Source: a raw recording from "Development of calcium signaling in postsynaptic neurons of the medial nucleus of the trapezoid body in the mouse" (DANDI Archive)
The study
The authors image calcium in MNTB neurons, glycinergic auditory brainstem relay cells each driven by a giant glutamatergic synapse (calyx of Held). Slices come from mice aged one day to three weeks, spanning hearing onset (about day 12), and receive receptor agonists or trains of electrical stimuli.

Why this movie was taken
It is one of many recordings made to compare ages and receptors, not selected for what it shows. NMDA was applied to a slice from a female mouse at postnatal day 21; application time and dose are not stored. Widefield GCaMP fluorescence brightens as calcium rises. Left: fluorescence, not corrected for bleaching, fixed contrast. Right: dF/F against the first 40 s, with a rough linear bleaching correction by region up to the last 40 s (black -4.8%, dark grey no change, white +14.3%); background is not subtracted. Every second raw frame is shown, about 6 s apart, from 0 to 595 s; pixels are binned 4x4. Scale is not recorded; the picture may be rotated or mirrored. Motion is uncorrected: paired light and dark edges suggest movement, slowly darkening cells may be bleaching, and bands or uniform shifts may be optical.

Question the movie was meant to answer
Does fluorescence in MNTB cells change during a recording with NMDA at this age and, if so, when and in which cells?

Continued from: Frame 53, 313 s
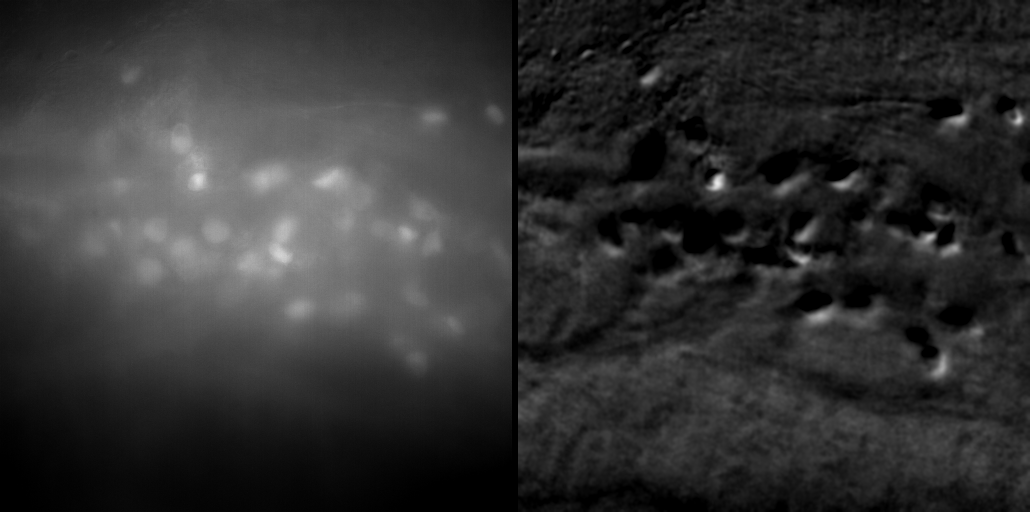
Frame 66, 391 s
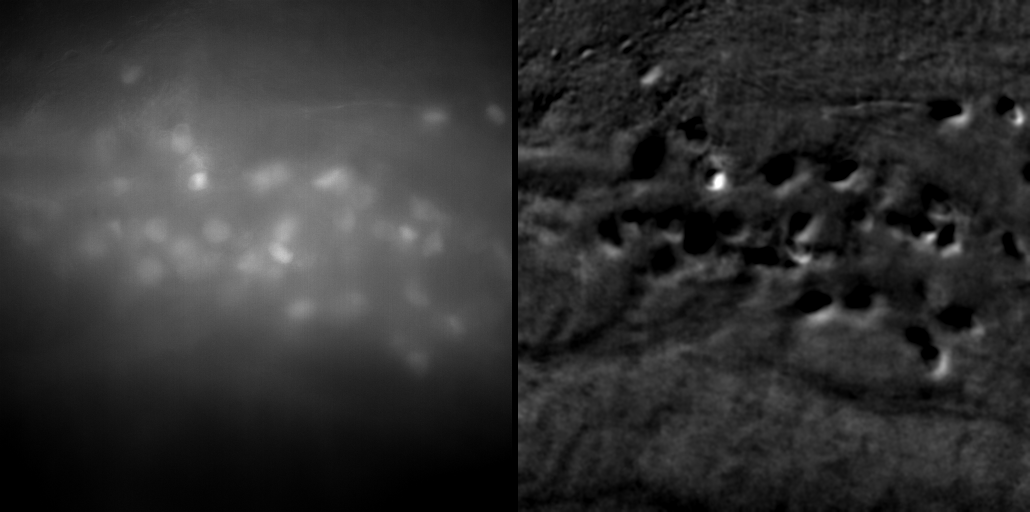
One small MNTB soma, the bright one beside the pale-centred cell, takes a second, smaller step up. Its GCaMP signal above the haze is level until about 343 s, then grows by roughly 8% by 373 s and holds to 391 s, while the tissue around it keeps fading. In dF/F the light area spreads from a crescent on one flank across most of the cell body, and the dark edge opposite shrinks. A cell failing to clear calcium, or one with unusual residual NMDA receptor influx, could climb this way. Refocusing remains plausible for so small a step, since its raw fluorescence barely rises and the bleaching correction could exaggerate a slow drift.

The other neurons do not follow: their light and dark flanks keep nearly the same shape, so a large sideways shift of the slice is unlikely. The dimming from before 301 s largely persists. Both neurons that lost GCaMP signal stay dark, and no other soma abruptly joins them. If NMDA is present, it has raised no shared, detectable calcium response.

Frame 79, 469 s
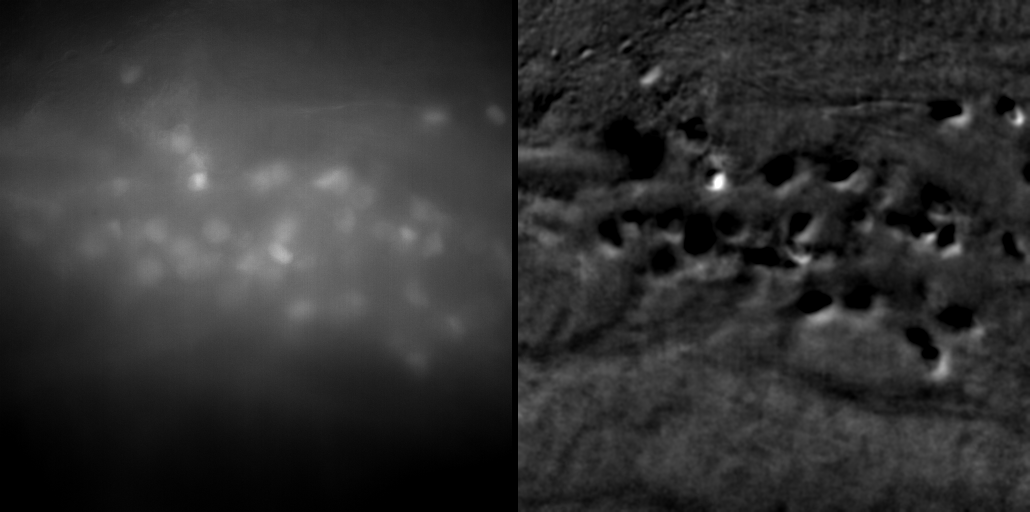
A third MNTB neuron loses its GCaMP signal, and this one lies directly beside the first. Its signal above the haze is steady until about 403 s, then drops by more than half between 409 and 427 s and is nearly gone by 439 s, with no return by 469 s. Surrounding cells keep their signal, so bleaching or a slice-wide shift is unlikely; membrane failure with escape of indicator is again probable, though a sustained calcium fall is not excluded. A gap of about six minutes between these neighbours suggests shared slicing damage or local vulnerability more than rapid spread of injury. The cell did not brighten above its surroundings beforehand, so no calcium surge or NMDA toxicity is established.

The field again brightens slightly to 421 s and then dims by about 5% by 445 s, while the slice makes another small jump in the direction of the earlier ones. The loss began before that jump, so the jump did not cause it; the dimming itself is probably mechanical or optical.

The small soma that had brightened holds steady until this jump, loses about 8% of its signal above the haze with it, and remains visible as the only lightened cell. No other neuron shows a rise, leaving no sign of a shared NMDA response.

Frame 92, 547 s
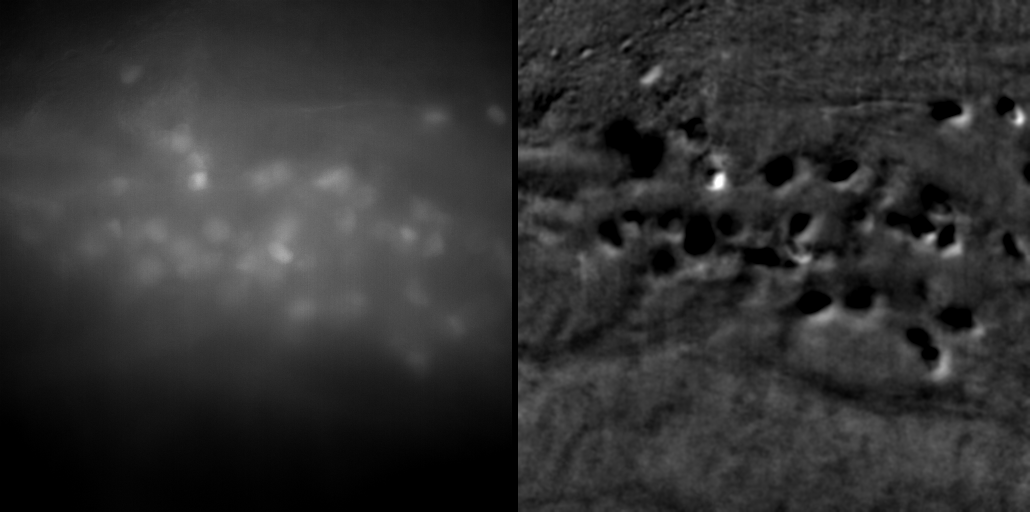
The MNTB neurons show no new calcium response over these 78 s. The surviving somata keep their relative GCaMP brightness and their flanks keep their orientation, so the slice is creeping only slowly. The small soma beside the pale-centred cell stays lighter than its baseline but fades a little with its surroundings, as bleaching on top of a calcium plateau or a stable focus shift would do, and no other neuron has joined it.

All three neurons that lost GCaMP stay dark, the latest for nearly two minutes, which favours lasting loss of indicator over a passing calcium fall. No fourth cell follows, so injury is not visibly spreading.

Tissue at both margins flickers, dimming strongly at 481, 493, 505 and 529 s and recovering in between while the central somata hardly change, again probably optical. The haze between somata ends slightly lighter. The regional correction, anchored to the end of the recording, could produce this, and could also flatten a slow shared calcium rise, but raw fluorescence shows no brightening to suggest one.

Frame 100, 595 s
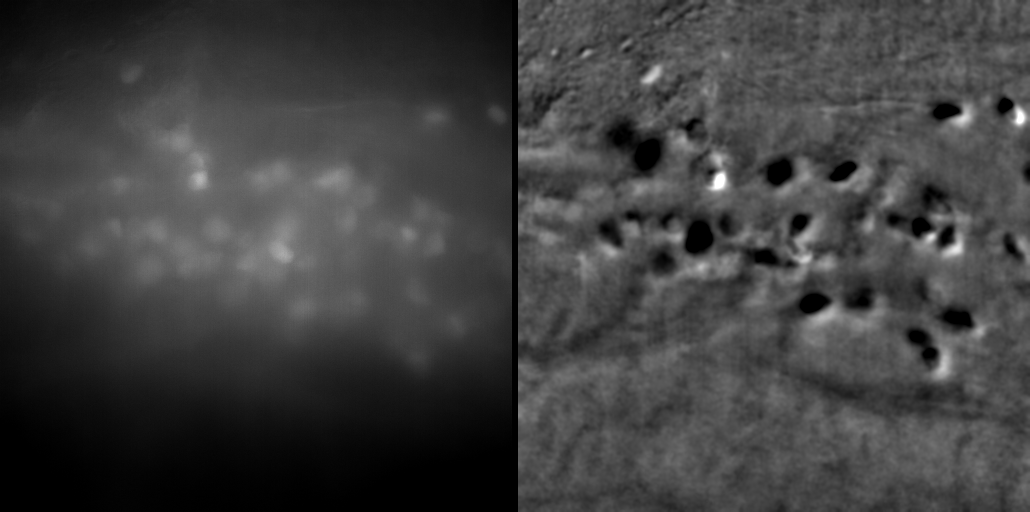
The MNTB neurons end the recording without a shared calcium response to NMDA. From 547 to 595 s dF/F lifts smoothly in somata, haze and poorly labelled tissue alike, while raw fluorescence shows no clear brightening. The bleaching correction, anchored to these last 40 s, probably causes most of this lift, although a small shared calcium rise cannot be excluded. Dark areas on many somata shrink with it, but their flanks keep the same orientation.

The small soma beside the pale-centred cell holds its raised signal without climbing. All three lost neurons stay darker than baseline. One of the adjacent pair lightens with the field, but no soma reappears there in raw fluorescence, so it has probably not recovered.

Overall, the clearest cellular events are three separate losses of GCaMP and one calcium-like rise, in the small soma between about 150 and 192 s. Weak NMDA receptor drive at P21 or magnesium block could explain why the others stayed silent, but so could agonist that barely reached the cells, or responses hidden by drift.

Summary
MNTB principal neurons relay calyx of Held input as precisely timed inhibition. NMDA receptors could admit calcium directly, and depolarization could recruit voltage-gated channels; reports differ on how far NMDA currents decline with maturity (PMC5541344, PMC4929335). In this P21 slice, no shared calcium rise appeared over 595 s. One cell, the small soma beside the pale-centred one, brightened from about 150 to 192 s by some 29% above its surroundings, with a smaller step at about 343-373 s. Three neurons abruptly lost GCaMP signal: one at 42-48 s, a bright central soma at 174-186 s (partly), and a dim neighbour of the first at 409-427 s. None recovered. The first left a faint halo spreading into the tissue, so its membrane probably failed and indicator escaped. Fluorescence in somata and haze fell together at about 276-301 s and again at 421-445 s, each time with a small jump of the slice. By 595 s the somata were dimmer and blurred, and the pale-centred cell had lost its crisp rim, so bleaching and focus drift probably both contributed.

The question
Partly. Fluorescence changes, and one soma shows a calcium-like rise in raw fluorescence (144 to 192 s), but no other cell does. Its onset near 150 s is close to when many somata brighten in three other recordings of the dataset: AMPA in the same mouse, NMDA at P21 in another animal, and NMDA at P14. That timing makes a response to NMDA in this one cell plausible, though application times are not stored. A further P21 NMDA recording also shows no convincing shared rise, so sparse responses at this age are not unique to this slice. The AMPA recording shows that tissue from this mouse can respond, but not that agonist reached these cells. Losses are best seen by comparing 30 with 60 s, 168 with 204 s, and 403 with 439 s. Weak receptor current, magnesium block, poor delivery, or responses hidden by drift and bleaching remain possible for the silent cells. A later positive control in the same field, such as high potassium, would be needed.

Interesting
First, three neurons lose signal at separate times, two of them adjacent. The spreading halo makes me confident that the first leaked indicator, moderately so for the others, but not of any NMDA role. Propidium iodide, a calcium-insensitive fluorescent protein and vehicle-only slices would test this.

Second, one small soma brightens within about 40 s and stays bright while its neighbours do not. It could retain NMDA receptors, clear calcium poorly, be injured or be another cell type. Confidence in a calcium rise is moderate, because light summed over a wider area also grows, which refocusing alone explains poorly; confidence in an NMDA cause is low. Ratiometric imaging with focus tracking, an NMDA antagonist and later identification of the cell would separate these.

Third, somata and haze dim together at 276-301 s and stay dim. A slight lift near 270-285 s also appears in the AMPA recording and in the other P21 NMDA recordings, and the slice jumps here, so perfusion, focus or illumination is likelier than acidification or lower calcium. A calcium-insensitive reference and logged lamp power, flow and drug timing would decide.

